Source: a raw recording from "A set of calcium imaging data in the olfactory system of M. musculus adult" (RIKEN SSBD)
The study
The authors use in vivo two-photon GCaMP imaging in the olfactory system of living adult mice, from sensory neurons to mitral/tufted cells, to compare activity during nasal airflow and during odors.

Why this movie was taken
It is one of several trials at different airflow rates in one olfactory bulb field (anterior2); this is rate 100 (probably mL/min), trial 2. It shows olfactory sensory neuron axon terminals in glomeruli; the GCaMP variant is not recorded. Both panels show the same 509 x 509 µm field, 1.99 µm per pixel. Left: fluorescence in gray, fixed contrast. Right: dF/F against the mean of 0-9 s, blurred by 4 µm: black no change, red +12%, yellow +32%, white +60% or more, blue -10%, cyan -20%. 104 frames, 0.429 s apart, each a 3-frame running mean, cover 0.0 to 44.2 s of a 45 s recording. Stimulus times are not recorded; an airflow onset near 13 s is only inferred from other trials of the series, and its end is unknown. There is no motion or bleaching correction, and the scan is too slow to resolve sniffs, so fast flicker or banding may be aliasing. The recording was not chosen for what it shows and may be uneventful.

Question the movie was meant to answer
Does the fluorescence of sensory axon terminals in the glomeruli change during nasal airflow at this rate, and if so where and when?

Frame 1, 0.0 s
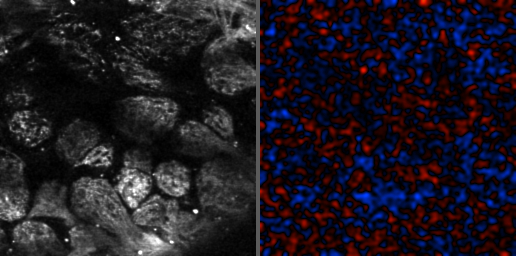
Olfactory sensory axons are at rest here, sitting in the glomeruli where they hand the nose's signals to the bulb. In the mouse, axons from neurons expressing the same odorant receptor converge on the same few glomeruli, so each rounded territory, here roughly 50-120 µm across, is largely one receptor's input channel. Streaming fibres at the upper and lower edges are probably axon bundles of the nerve layer running in to their targets. The dark gaps between glomeruli probably hold unlabelled juxtaglomerular cells and blood vessels.

When spikes reach a terminal, calcium enters through voltage-gated channels, triggers glutamate release onto mitral, tufted and periglomerular cells, and brightens GCaMP. Other work shows that many sensory neurons respond to mechanical pressure as well as odors, so airflow alone could drive some glomeruli. This trial tests that.

For now no glomerulus stands out as active: dF/F is a weak mixture of rises and falls that follows no glomerular outline, as expected within the baseline period. Its faint horizontal banding may be aliased breathing or motion. Terminals already differ in resting fluorescence, but axon density, GCaMP expression and resting calcium could all contribute, so a brighter glomerulus is not necessarily a more active one.

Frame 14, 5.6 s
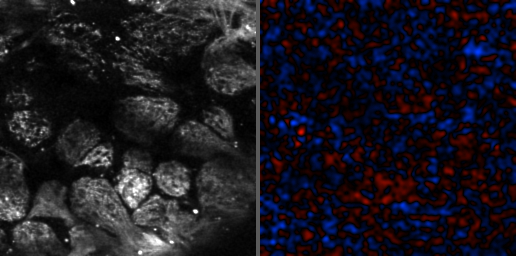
The sensory axon terminals stay at their resting calcium level, and no glomerulus has begun a response. At 5.6 s a weak rise, roughly 10% or less, spreads over the brightest glomerulus and its round neighbour, but the same area was slightly below its mean at 0.0 and 3.9 s. The patch does not build up and is no larger than the flicker elsewhere, so I do not count it as an event.

In other work, breathing drives rhythmic calcium entry into some sensory terminals even without added odor. A small breath-linked signal, undersampled by this slow scan, could therefore contribute here, but so could noise or slight tissue movement, and these frames cannot separate them. The glomeruli and their fibre texture stay in place, with no obvious shift or change of focus. This steadiness gives a usable reference: airflow-driven calcium entry should last across several frames and fill one glomerulus's outline.

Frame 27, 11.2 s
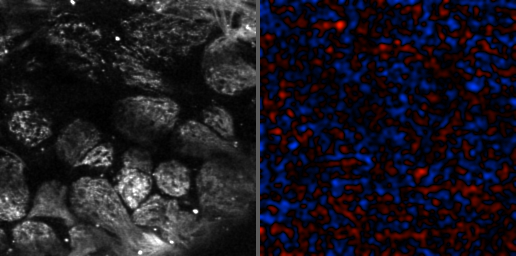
The sensory axon terminals are still at rest, with no sustained calcium rise filling any glomerulus. The weak patch over the brightest glomerulus and its neighbour fades by 7.3 s, supporting the earlier decision not to count it. A spot only about 10 µm across, at the edge of the small, coarse-textured glomerulus, shows at 7.3 and 8.6 s and is gone by 9.4 s. It sits against a dark gap, where low resting fluorescence exaggerates dF/F and slight tissue movement could produce it, so it is weak evidence for local terminal activity.

At 11.2 s, the weak streaks cross glomerular borders and gaps. Input from one receptor type should instead respect those borders, so breathing-linked movement or aliasing is more likely. The frames after 9 s lie outside the reference period, yet show no clear drift. The inferred airflow onset is still ahead, so this quiet says nothing yet about mechanical sensitivity.

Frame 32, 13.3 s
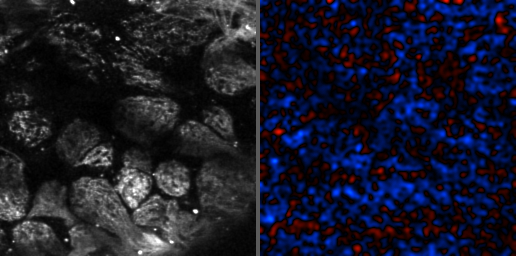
The sensory axon terminals show no calcium response as the inferred airflow onset, near 13 s, arrives. A weak arc along the rim of the round glomerulus, on the side facing the brightest one, shows from 11.2 to 12.4 s and is gone by 12.9 s. It never fills the glomerulus, and the running mean stretches a single brief fluctuation over about three frames, so slight movement of that edge explains it at least as well as calcium entry.

By 13.3 s fluorescence is 1-4% below its mean in most glomeruli at once, while the wide dark area without labelled terminals barely changes. Juxtaglomerular cells can suppress calcium entry into these terminals through GABA-B and D2 receptors, but a dip shared by so many receptor channels suits a small focus change or breathing movement better. With so little time after the inferred onset, the absence of a rise does not yet argue against airflow sensitivity.

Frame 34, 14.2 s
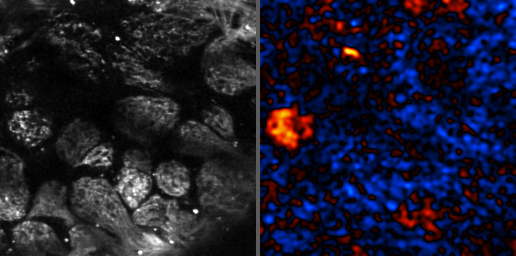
Sensory axon terminals in one glomerulus have begun to load with calcium: the isolated, coarse-textured one set apart from the packed cluster. It rises weakly at 13.7 s and by 14.2 s averages about 12%, with 16% in its stronger half and strands above 20%, across an outline about 85-90 µm wide. The rise builds, respects the border and leaves neighbouring glomeruli unchanged, so movement or a focus shift explains it poorly. Spikes in axons sharing one receptor are the likely source, opening presynaptic calcium channels and presumably releasing glutamate. The side facing the cluster rises about half as much, perhaps because its terminals are fewer or less active.

A short streak about 35 µm long among the loose punctate axons climbs in step, to nearly 20%. It also lights up at this time in five other trials of this field, at rates from 50 to 300, so it is probably an axon segment or small group of terminals answering the same stimulus. Weak rises also appear in the small glomeruli below the round one and at the upper edge.

The timing fits the inferred airflow onset, but three-frame averaging blurs the start. Response in so few channels could reflect mechanosensitivity or a trace odor carried by the air.

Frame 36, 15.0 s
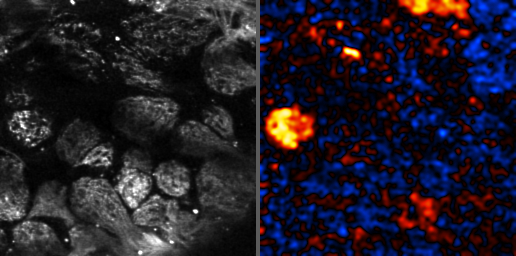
Calcium is still building in the sensory terminals, and a second large territory has joined the isolated glomerulus. The isolated glomerulus averages about 25% by 15.0 s, with 30% in its stronger half and strands above 40%, and most of the gain came by 14.6 s. Its side facing the cluster reaches about 16%. All parts responding fits shared drive from one receptor type, with uneven strength perhaps reflecting terminal density.

At the upper edge, a territory about 130 µm wide, cut off by the field, averages about 18%, with parts near 30%. It was only about 4% above baseline at 14.2 s, so it lags the isolated glomerulus by roughly half a second to a second. A slower build-up could reflect weaker or slower sensory drive, though averaging blurs timing.

The small glomeruli below the round one hold a weak rise of about 7%, with patches near 12%. The short streak reaches about 30%, as strong as the best part of the isolated glomerulus, which suits active axons. The large fibre-wrapped glomerulus stays slightly below baseline; presynaptic inhibition or a focus change could explain that.

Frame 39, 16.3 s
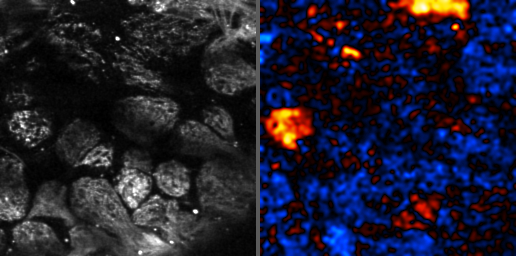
The two strongly driven sensory inputs now part ways. Terminals in the upper-edge territory keep loading calcium, averaging about 27% and exceeding 40% in places by 16.3 s, while the isolated glomerulus stops climbing and slips from about 25% to 17% on average, still across its outline. If both inputs share the same airflow, their sensory neurons probably differ in sensitivity or adaptation. In other work, calcium-calmodulin feedback on transduction channels limits sustained firing, and GABA-B and D2 receptors can restrict calcium entry at the terminals. About a third of the rise is lost within 1.3 s, too much for the slight movement of the field to explain easily.

The small glomeruli below the round one keep a weaker rise, now about 4% on average, as two patches divided by a thin unresponsive line, perhaps a glomerular border. The presumed axon segment also eases, from about 30% to 22%.

At the lower edge a new change begins: a patch beneath the fibre-wrapped glomerulus, near baseline at 15.0 s, falls to about 8-10% below it. Much of the packed cluster drifts a few percent down as well, across several glomeruli, where a focus change remains possible.

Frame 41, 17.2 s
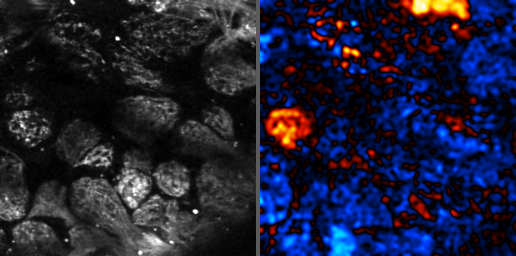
Sensory drive is now easing in one strong channel while it holds in the other. Terminals in the isolated glomerulus slip further, from about 17% to 14% on average, whereas the upper-edge territory stays near 27%, with its strongest parts above 40%. This continued split supports channel-specific decline, through receptor-neuron adaptation or presynaptic inhibition.

The small glomeruli below the round one lose nearly all of their rise, leaving a narrow strip, as a brief, adapting input would. The presumed axon segment weakens to about 18% and begins to split, with small decreases beside it. Such side-by-side pairs, also seen along the paired glomeruli farther up, suggest a displacement of well under a micrometre, which can roughen the streak's outline. The streak still follows the isolated glomerulus in time, so it probably reports axon activity as well.

In a patch about 50-65 µm wide at the lower edge, fluorescence falls to roughly 15% below baseline. Sensory axons have resting activity to lose (PMC13116878), and this patch also falls in the other trials of this field. Reduced tonic input or presynaptic inhibition in one channel is therefore more likely than a chance focus change, though movement that repeats with the airflow is not excluded.

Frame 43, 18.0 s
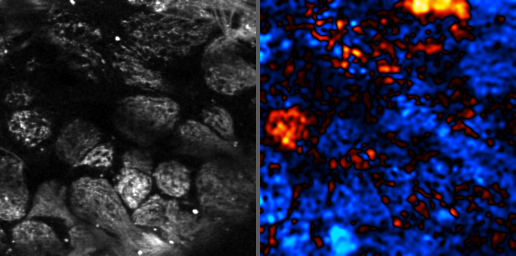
Sensory drive continues in the upper-edge territory, where terminals average about 24%, while the isolated glomerulus eases to about 10%. It has now lost more than half of the calcium rise it held at 15.0 s, and only its stronger strands remain near 20%. Partial adaptation or presynaptic inhibition, reducing calcium entry while some drive persists, would fit this. The sustained rise in both channels is compatible with continuing airflow, but slow calcium clearance and indicator decay could prolong it, so it does not time the end of the stimulus.

Weak decreases of roughly 5-6% become more continuous across the large oval glomerulus and the paired glomeruli. In the fibre-wrapped glomerulus the decrease stops sharply along one border, which suits channel-specific inhibition, yet a focus change could also end where labelled terminals meet a dark gap. The lower-edge patch deepens slightly to about -17% and ends abruptly at its own border, while fluorescence just outside changes by only 2-3%. Such confinement favours lost resting calcium in one channel.

The small glomeruli below the round one no longer rise as a whole and keep only broken spots beside small decreases, which slight displacement could produce.

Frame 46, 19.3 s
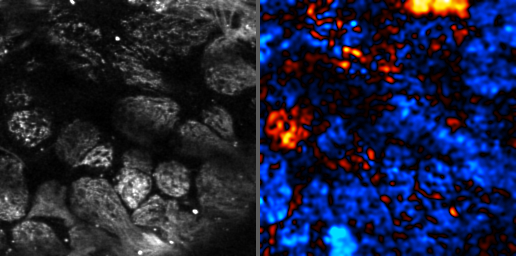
Sensory drive persists in the two large responding channels with little net change. Terminals in the upper-edge territory average about 24%. Those in the isolated glomerulus hold at about 10%, so its earlier decline has levelled off. A plateau fits continued drive against partial adaptation or presynaptic inhibition. The rise is now patchier inside the glomerulus, with its coarse strands more distinct; uneven terminal activity or a slight shift of those strands could produce this. The presumed axon segment also holds, near 15%.

Weak decreases now cover the brightest glomerulus and its round neighbour more evenly, while thin rises trace part of the round one's border. A compact bright spot nearby carries a rise on one side and a fall on the other, from a shift of less than half a micrometre. Such rims and specks are poor evidence for axon activity. Displacement alone explains the broad decreases less well; a focus change or modest presynaptic inhibition could add to them. The large glomerulus beneath the upper branching fibre bundle also sits about 6% low across its outline.

The lower-edge patch remains near -17%, much deeper than its surroundings, so a lasting fall in that channel's resting calcium is the likeliest reading.

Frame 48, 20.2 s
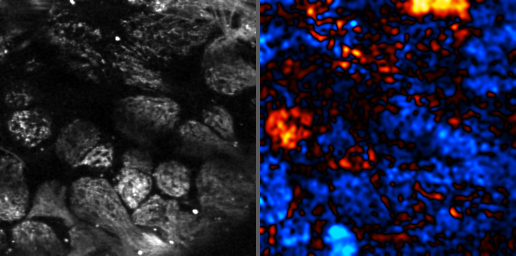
Sensory drive continues in both strong channels, and the small coarse-textured glomerulus tucked beside the dim, finely striated one may gain weak activity. It averages only about 3%, with scattered spots near 10%. This glomerulus is driven more strongly in other trials of this field, at rates 50, 200 and 300, so weak calcium entry here is plausible. However, the rise is strongest along the lower border, spills slightly into the dark gap and has a small decrease beside it, so slight displacement remains a rival.

Terminals in the isolated glomerulus stay near 10%, but the gaps inside the response fill in, so its earlier patchiness was probably fluctuation or slight movement of its strands rather than lasting silence of some terminals. The upper-edge territory holds near 23-25%, consistent with slow or little adaptation.

Weak decreases ease slightly across several packed glomeruli together. That partial recovery argues against bleaching as their only cause and suits a shift of focus or changing inhibition. The lower-edge patch does not join this recovery and stays near -16%, so its lower calcium is probably a separate, channel-specific change.

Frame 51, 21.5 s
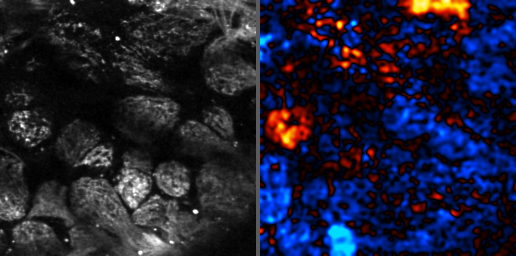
Sensory terminals in the two large responding channels are still loaded with calcium, so some drive probably persists about 8 s after the response began. The upper-edge territory averages about 24%, and the isolated glomerulus about 11%, with strands above 20% and one small gap inside it. The presumed axon segment holds near 14%. A balance of continued calcium entry and clearance would give such plateaus.

The small coarse-textured glomerulus does not build on its faint rise. It falls back to about 1%, spreads past its lower border into the dark gap and keeps a small decrease beside it, so this bout gives little evidence of terminal activity.

Decreases fade further across the packed cluster, in several glomeruli at once, while thin border rises shrink with them. That shared recovery suits tissue easing back toward its baseline position or focus. The left-edge glomerulus, at about -7%, the large oval one, near -5%, and especially the lower-edge patch, near -18%, stay low while their neighbours recover. Reduced resting input or presynaptic inhibition is therefore likely in the patch and possible in the others.

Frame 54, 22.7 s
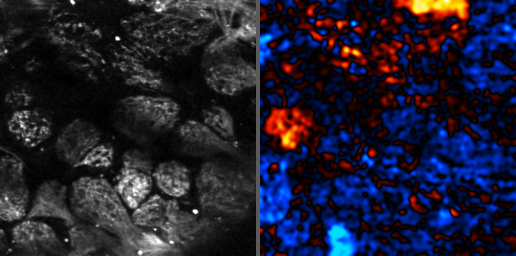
Sensory drive probably continues in the two strong channels, with little net change. Terminals in the upper-edge territory average about 26%. The isolated glomerulus stays at about 11%, strongest toward its lower side, and the small gap inside its response closes again. That gap therefore looks like fluctuation rather than a group of terminals falling silent. No second burst or sudden drop marks a change in stimulus.

The small coarse-textured glomerulus loses its remaining rise and returns to baseline on average, keeping only broken strips along its border. A neighbouring speck still pairs a rise with a decrease, so slight displacement explains these strips better than calcium entry.

The decrease in the large oval glomerulus eases to about 2%, while the left-edge glomerulus stays near -6%. Weak decreases return in parts of the packed cluster. Most of these shallow, shifting changes suit small focus changes more than lasting presynaptic inhibition. The lower-edge patch behaves differently: it has held near -17% for more than 5 s, through these shifts and within a sharp border. A sustained fall in one channel's resting calcium explains it best.

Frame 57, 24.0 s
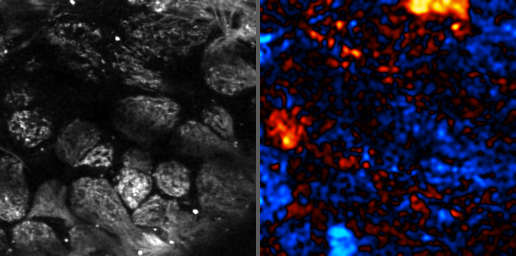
Sensory drive appears to be weakening in the isolated glomerulus, where the average falls from about 11% to 8-9% by 24.0 s. The side facing the packed cluster, which has risen about half as much throughout, thins into separate spots, while the core and lower side keep strands near 20%. If calcium entry is falling through adaptation, presynaptic inhibition or weaker drive, the weakest terminals would be the first to drop out of view. The presumed axon segment eases over the same second, from about 17% to 12%, so the change may be shared. The upper-edge territory stays near 25%, so sensory drive probably persists there, and this interval alone gives no clear sign that airflow has stopped.

Weak rises return along the lower border of the small coarse-textured glomerulus and between the left-edge glomerulus and its dim wedge-shaped neighbour. Both spread across borders or into gaps, so displacement explains them better than a new input channel. Decreases ease again in parts of the packed cluster, while the lower-edge patch begins to lift, to about -15%.

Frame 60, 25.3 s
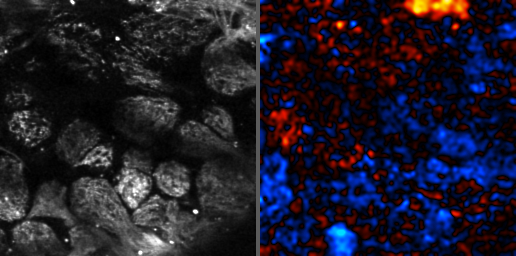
Sensory drive now falls in all the responding channels, suggesting that the stimulus itself has weakened or stopped. The isolated glomerulus drops from about 8-9% to 4% between 24.0 and 25.3 s, the presumed axon segment from about 12% to 3%, and the upper-edge territory, slower to go, from about 24% to 20%. The lower core of the isolated glomerulus, which had held while its weaker side thinned, loses its strongest spot as well. Clearance winning over calcium entry would give these falls. Adaptation or presynaptic inhibition could lower any one channel, but a common cause explains the near-simultaneous start better. In most other trials of this field the same channels also begin to fall near 24 s, which points to the end of airflow, although its time is not recorded.

The lower-edge patch also recovers, from about -15% to -12%, as a channel released from airflow-linked suppression would. Weak decreases persist in the left-edge glomerulus and the packed cluster, so a small focus change may still contribute there. In the lower of the paired glomeruli, a drop of about 5% gathers into a compact patch, shallow and not yet secure.

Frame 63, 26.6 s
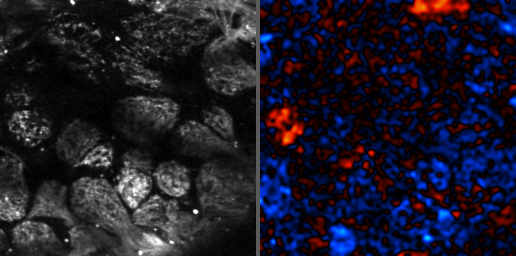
Calcium is clearing from the upper-edge terminals, which fall from about 20% at 25.3 s to 9-10% by 26.6 s, the steepest part of their decline. They follow the isolated glomerulus and the presumed axon segment by about a second. The segment is already back near baseline, whereas the isolated glomerulus settles at a small residue of about 6%, slightly up from 4% and held mainly in its core. A stop in airflow would remove the drive from all three channels, with differences in firing, calcium clearance or local inhibition setting how fast each empties. The small rebound in the isolated glomerulus is within its usual fluctuation and does not argue for renewed drive.

The lower-edge patch recovers in parallel, from about -12% to -9%, and the left-edge decrease eases by about 1%. Release of suppressed terminals fits the patch, which is regaining resting calcium as driven channels lose theirs. Some tissue movement could add to these changes. The compact drop in the lower paired glomerulus breaks up within a second and gives little support for reduced terminal calcium there.

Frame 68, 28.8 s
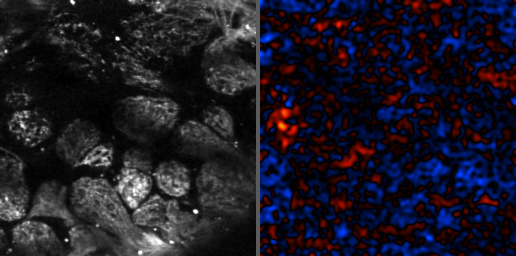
Calcium entry in the upper-edge channel has largely stopped. Its terminals fall through about 6% at 27.0 s to 2% by 28.8 s, so nearly all of their plateau is lost in about 4 s from 24.5 s. So rapid a loss after a long plateau suits withdrawn sensory drive, with calcium cleared. The isolated glomerulus keeps a faint residue of about 4%, with a few core strands near 10%, so its neurons or calcium clearance may recover more slowly, or a low background drive may remain.

The lower-edge patch climbs back from about -8% to -2%, the mirror image of the driven channels. Tissue shifts over this interval are well under half a micrometre and the change stays within the patch, so the return of resting input, or release from inhibition, is the likely cause. The shallow decreases in other glomeruli also ease, where a focus change could contribute.

The small coarse-textured glomerulus holds an average rise of about 3%, with a strip near 10%, for nearly 2 s. Because it lasts and lies inside the outline, weak terminal activity is credible.

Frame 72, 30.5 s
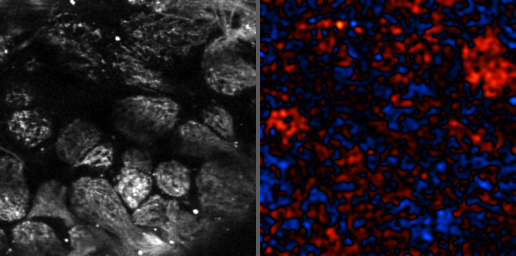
Sensory drive now appears to enter a new channel: the large glomerulus just beneath the upper branching fibre bundle. Its terminals rise first in a strip in the half away from the bundle, averaging about 2% there at 28.8 s. The rise then strengthens and spreads to average about 6% across most of the visible outline by 30.5 s, with spots above 10%. This ordered build-up within one border suits calcium entry in a shared-receptor population. It starts about 15 s after the first responses and 4-5 s after the driven channels began to fall. It could reflect a response to airflow ending, release from presynaptic inhibition, or slow drive. A similar late rise appears here in two other trials of this field but not in three more, so the channel is capable of it without being obliged to.

Decreases also ease across the packed cluster, and a rise-and-fall pair appears among the punctate axons, so focus or movement could contribute; both look smaller than this rise.

The isolated glomerulus keeps its residue of about 4-5%. The small coarse-textured glomerulus briefly gathers about 5%, then falls back to about 2%, consistent with weak, fluctuating activity. The upper-edge channel stays quiet, and the lower-edge patch has returned to baseline.

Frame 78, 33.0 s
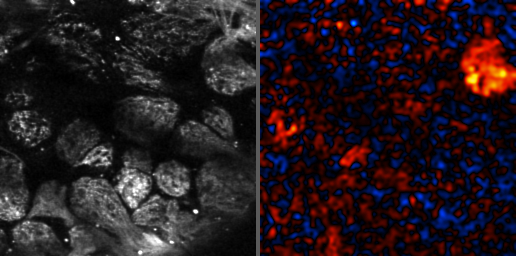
Sensory drive keeps building in the late channel, the large glomerulus beneath the branching fibre bundle. Its terminals climb from about 6% to 12-14% on average over 2.5 s, with peaks above 20% in the half away from the bundle, where the rise began. Neighbouring glomeruli show no matching rise, and the signal drops to nothing within a few micrometres of the border, so calcium entry explains this far better than focus or movement. The climb takes several seconds, against about one second in the isolated glomerulus, suggesting gradually recruited or increasingly active sensory axons. A response to airflow ending would fit the earlier fall of the driven channels, but without stimulus times, delayed drive or lifted presynaptic inhibition remains possible.

The small coarse-textured glomerulus holds a compact rise of about 3-5% on average from 31.3 s, with parts near 10%. It matches the outline and outlasts earlier flickers, so weak terminal activity is more likely than displacement. The isolated glomerulus stays near 5%, a weak residual signal with only small fluctuations.

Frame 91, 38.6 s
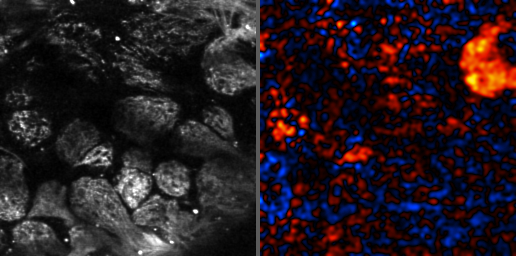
Sensory drive in the late channel has levelled off and is being sustained. Terminals in the glomerulus beneath the branching bundle rise a little further, to about 16% near 35 s, and then stay at about 14-16% through 38.6 s, with strands above 20%. The rise evens out and strengthens toward the bundle, leaving a crescent beside a dim, unresponsive notch that may lack labelled terminals or belong to another territory. The upper-edge channel lost most of its signal within about 4 s, so slow clearance alone would probably not hold this plateau; calcium entry likely continues. A brief off-burst therefore fits poorly. A prolonged response to the end of airflow, lifted presynaptic inhibition, or lasting delayed drive all remain possible, and a late rise at a similar time in two other trials of this field links it to the stimulus sequence more than to chance.

The isolated glomerulus weakens to about 2% near 36.9 s, then regains about 6% by 38.6 s, with spots near 15%, consistent with fluctuating residual drive. The small coarse-textured glomerulus thins to about 1% near 36 s, then strengthens to about 5%; flanking decreases keep displacement as a rival. Other glomeruli stay within about 3% of baseline.

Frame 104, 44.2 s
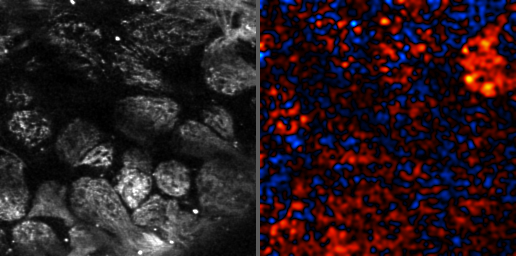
Sensory drive is now waning in the late channel beneath the branching bundle. Its terminals slip from about 16% to 10% on average over the last 5 s, with gaps opening and the strongest spots left in the half away from the bundle, where the rise began. This decline is slower than the upper-edge channel's collapse, so firing or calcium entry probably tapers through adaptation or presynaptic inhibition rather than stopping abruptly.

The small coarse-textured glomerulus holds a compact rise averaging 5-7% until about 41.2 s, with parts near 14%, then weakens to 2-3% by 42.0 s. Its flanking decreases weaken and change sides while the rise persists, so a weak bout of calcium entry is more likely than displacement alone. The isolated glomerulus fades to about 2-3%, little above baseline.

By 44.2 s a weak rise crosses several packed glomeruli and lifts the once-suppressed lower-edge patch to about 7% above baseline. Its spread across borders suits movement or focus change, though the patch could also be overshooting. Overall, the trial shows a few channels driven, one probably suppressed and one responding late, but cannot separate mechanical drive from trace odor.

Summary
Olfactory sensory axons carry spikes from the nose into glomeruli, each largely one receptor's channel. Calcium entering their terminals triggers glutamate release and brightens GCaMP. Terminals were quiet until 13.3 s. The isolated coarse-textured glomerulus then began to load at 13.7 s, averaged about 25% by 15.0 s (strands above 40%), and declined to a plateau near 10%. A short axon segment among the punctate axons followed the same course. The upper-edge territory joined at 14.2 s and held about 24-27% (over 40% in places). From about 24 s all three fell: the segment and the isolated glomerulus first, the upper edge mainly between 25.3 and 27.5 s, probably because sensory drive was withdrawn. A sharply bordered patch at the lower edge did the opposite, dropping to about -17% from 17 to 23 s and recovering by 29 s, probably a loss of resting calcium in one channel. Terminals beneath the branching bundle rose only from about 29 s, peaked near 16% on average at 35 s, and eased to 10% at the end. The small coarse-textured glomerulus gave a weak rise, clearest after 31 s. Most other glomeruli showed only shallow changes, for which movement or focus competes with inhibition.

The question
Largely answered for where and when. Sensory terminals do change during the trial, in few channels. The isolated glomerulus, the axon segment and the upper-edge territory rise within about two seconds of the inferred airflow onset; 15.0 s shows this best, against rest at 0.0 s. The frame at 20.2 s shows the plateaus and the suppressed lower-edge patch, 25.3 and 26.6 s show the shared fall under way, and 44.2 s shows the late channel still raised. The same early responses and the same lower-edge decrease recur in five other trials of this field, so spontaneous activity is an unlikely cause. Stimulus times are not recorded, but most of those trials also begin to fall near 24 s, suggesting roughly 10 s of airflow. Trace odor is not excluded. The trial at rate 300 drives the isolated and small glomeruli far more strongly, but the one at rate 50 exceeds this one, so these few trials do not establish how responses depend on flow rate.

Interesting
1. The late glomerulus lies weakly below baseline at 15.0 and 20.2 s, while the early channels are active, then rises near 29-30 s, some 4-5 s after they begin to fall. Its terminals may be released from inhibition, or answer airflow ending. The rise is secure and recurs in two of five other trials; the earlier decrease may be focus, so I hold the mechanism with low confidence. Vary airflow duration with recorded times, and block GABA-B receptors.

2. The lower-edge patch is suppressed while other channels are driven. Its border is sharp, it outlasts the drive by a few seconds and it repeats across rates 50 to 300. Airflow may lower tonic firing in its sensory neurons, or lateral inhibition may reduce calcium in their terminals. I am fairly confident that the decrease follows the stimulus, less so in its cause, because movement locked to airflow is not excluded. Test with a calcium-independent axon label and recordings from the sensory neurons.

3. The upper-edge channel builds more slowly and plateaus, whereas the isolated one peaks early and loses more than half its rise within 3 s. Receptor types may differ in sensitivity or adaptation. Within the isolated glomerulus, the side facing the cluster responds about half as strongly throughout, perhaps from lower terminal density. I am confident in both contrasts but not in their causes, because the field edge cuts the upper territory. Repeat with the whole territory in view and faster, motion-corrected imaging.

